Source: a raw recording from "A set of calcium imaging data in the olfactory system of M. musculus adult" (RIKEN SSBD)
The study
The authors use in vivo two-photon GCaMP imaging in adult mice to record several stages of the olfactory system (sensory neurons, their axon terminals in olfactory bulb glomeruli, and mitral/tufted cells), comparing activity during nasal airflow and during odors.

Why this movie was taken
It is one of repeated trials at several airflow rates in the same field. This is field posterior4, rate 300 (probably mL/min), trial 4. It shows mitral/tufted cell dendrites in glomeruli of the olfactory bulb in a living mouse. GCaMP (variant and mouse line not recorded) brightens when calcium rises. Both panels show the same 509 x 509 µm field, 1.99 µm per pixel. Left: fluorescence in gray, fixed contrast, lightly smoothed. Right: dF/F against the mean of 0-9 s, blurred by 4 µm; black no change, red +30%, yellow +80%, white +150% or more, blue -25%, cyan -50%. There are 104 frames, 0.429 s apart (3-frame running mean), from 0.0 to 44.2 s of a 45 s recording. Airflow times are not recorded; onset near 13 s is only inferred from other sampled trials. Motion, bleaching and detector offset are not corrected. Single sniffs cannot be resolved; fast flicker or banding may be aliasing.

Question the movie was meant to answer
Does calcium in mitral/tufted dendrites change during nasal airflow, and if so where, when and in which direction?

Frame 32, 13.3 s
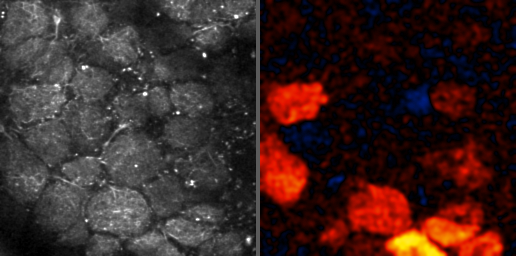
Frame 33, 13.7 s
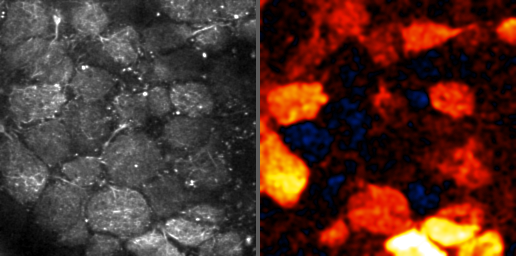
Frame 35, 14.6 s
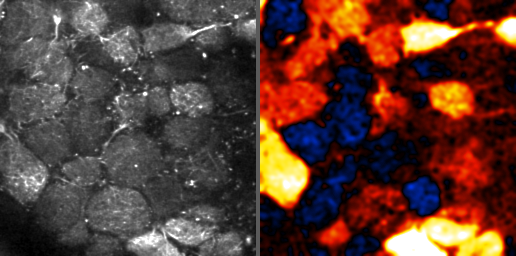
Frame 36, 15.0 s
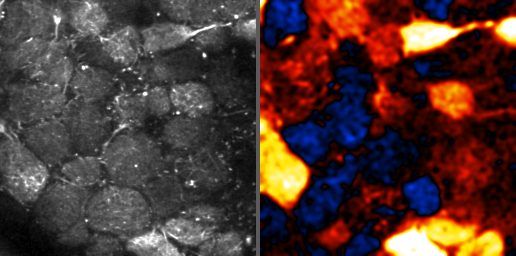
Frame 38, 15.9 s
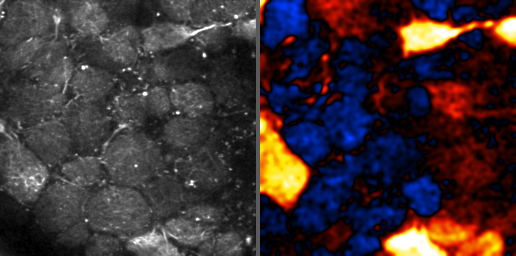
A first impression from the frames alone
Two distant glomeruli go through excitation, suppression and then a late excitation that outlasts the probable stimulus by about 20 s. Frames: the left-side tuft that surges after 27 s fills the same outline as the upper left-side tuft that fired at 13.3 s. Between these times it passes below its mean. The large lower glomerulus follows the same sequence but recovers later, at about 31 s. Both are still raised at 44.2 s. Notes report that repeats share the late pattern. GCaMP decay of about a second cannot hold a signal this long, so calcium entry must continue. Inference: returning breath-driven input to tufts whose receptors or inhibition were reset by the flow, or a slow neuromodulatory or circuit after-effect. The small glomerulus's larger neighbour was also excited early but shows no late rise, so brief onset excitation alone does not predict it.

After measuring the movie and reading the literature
Smell-map units reactivate after nasal airflow stops
In four of four trials at the highest airflow rate, two clusters of output-cell branches in a mouse's smell centre brightened when air entered the nose, dipped below rest, then brightened again seconds after the air had apparently stopped and stayed bright to the end of the recording; in the one low-rate trial they did not.

What is missing comes first. There is no recording without airflow, no sensory-axon movie of this field, no breathing trace and only one trial each at rates 200 and 50. The cause and its site are therefore untested.

What is seen is robust at rate 300. In 4 of 4 trials the upper-left glomerulus brightens at onset (+83% in the main movie), drops below baseline during flow (-5 to -7 SD), climbs again half-way by 27.5 s and is still about +40% at the end of the main movie. The large lower glomerulus also brightens, dips and returns in 4 of 4, but its dip during flow is marginal (-0.8 to -2.7 SD) and becomes clear only at 24.2-26 s. Its late rise begins around 30-32 s and is +32% at 40 s in the main movie. Flow is inferred to end near 23.6 s, from a sharp fall of the bottom glomerulus in the 300 and 200 trials. Outlines match early and late, although fine texture matches weakly in the lower glomerulus, so different dendrites may carry its two phases. The reader's 'two glomeruli' understates it: 12-14 of 59 segments follow the sequence in each 300 trial, 8 at 200 and none at 50.

Flow rate is the informative comparison. At 50 both glomeruli stay excited during flow and relax without a late rise. At 200 the response during flow is largely lost and a late rise appears; at 300 it is stronger. One caution is that the 50 trial lies in a slightly different plane or position. I first thought delay grew with flow in general. It does so in the lower glomerulus (+20% crossed at 28.3 s against 31.3-33.9 s), but in the upper-left the difference is one or two frames, within smoothing, so I drop the general claim.

The account I favour is recovery after over-strong drive. Rebound from inhibition remains close behind: segments suppressed without early excitation also rise late (8-13 of 59), though suppression depth is a weak predictor and the right-hand glomerulus never rebounds. Some segments rise late at every rate, against a single flow-dependent process. Breathing changes and odour traces in the air stay open.

The processing cannot make a 20-s signal: it is present in absolute fluorescence and without gamma correction.

The source paper was not found; the file name suggests a figure there. Long post-odour mitral/tufted activity is published (PMC13066794). What remains new is the flow-dependent late return, with no odour listed, in glomeruli that fired at onset: a new case of a known kind, in one field.

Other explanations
1. Release from inhibition or circuit rebound (about 27%). For: 8-13 of 59 segments per 300 trial are suppressed without early excitation and rise late; excited-and-suppressed segments with no late rise are few (0-3 of 59). A small glomerulus that is only suppressed rises late at all rates. Against: depth of suppression predicts the late signal weakly (rho -0.16 to -0.27 at 300, about 0 at 200 and 50); the right-hand glomerulus is excited, then suppressed, and never rebounds; the lower one rises about 8 s after inferred flow end.

2. Changed breathing, arousal or neuromodulation after flow (about 15%). For: 29-39 of 59 segments are raised late at 300, breathing unseen. Against: latencies differ between glomeruli and repeat across trials (late map r 0.83-0.87).

3. Odour traces, temperature or humidity in the air instead of mechanical force: about 40% as origin of the drive (overlaps all circuit accounts). Not separable here.

4. Time-in-recording drift, laser effect, bleaching (about 4%). Against: equal-length rate-50 movie ends at -0.02 and +0.07 in these glomeruli. That is one movie, with airflow, not a blank.

5. Focus shift or different structures (about 4%). Against: outlines match, little drift. Not fully excluded within the lower glomerulus, where texture matches weakly.

6. Indicator decay of the onset response (under 1%): excluded in the upper-left by the dip below baseline in 4 of 4; in the lower by the dip after flow.

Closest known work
Nearest, opened in passages: PMC13066794 (iScience 2026). Mouse mitral/tufted glomerular calcium after odours: OFF responses, units suppressed during odour active afterwards, odour information lasting through 50-s intervals. Left as new here: no odour was listed for this series, the same glomerulus is active at onset and again late (early and late maps uncorrelated, rho about 0, a check, rather than anticorrelated), and the late phase depends on flow rate in two glomeruli.

PMC3578271 (opened in passages): juxtaglomerular odour OFF responses whose timing tracks stimulus length; different cells, odours, transient.

PMC8059884 (opened in passages): suppression of mitral/tufted calcium mostly mirrors reduced glutamate input; some increases outlast odour. Odours, short trials.

PMC3027679 (opened in passages): nasal flow rate reshapes rat bulbar odour responses; 5 s post-stimulus only.

Not opened: PMC3761593 (Patterson 2013 odour afterimage; not in the open collection; title from a reference list), PMC4585128 (abstract only, a check: habituation after a 30-s odour reflects reduced peripheral input).

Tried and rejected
Rejected as causes: duplicated trials, gamma display scaling, dF/F normalisation, drift, bright-neighbour spill. Rejected as my own claim: a general growth of delay with flow rate; it survives in the lower glomerulus only. Narrowed: suppression during flow in the lower glomerulus. Suppression depth or onset size as predictors of the late signal: weak or none. A slow ripple near 0.35 Hz in the bottom glomerulus repeats but may be aliasing and was not used. A first overlap of about 0 for the lower glomerulus was a threshold error, replaced in a check. 

Could processing of the raw data produce it? The 3-frame running mean blurs latencies by about one frame and cannot make a 20-s signal. The 0-9 s baseline sets zero but not the late rise, which is present in absolute fluorescence. Averaging over a glomerulus could merge different dendrites into one three-phase trace, which is possible in the lower one.

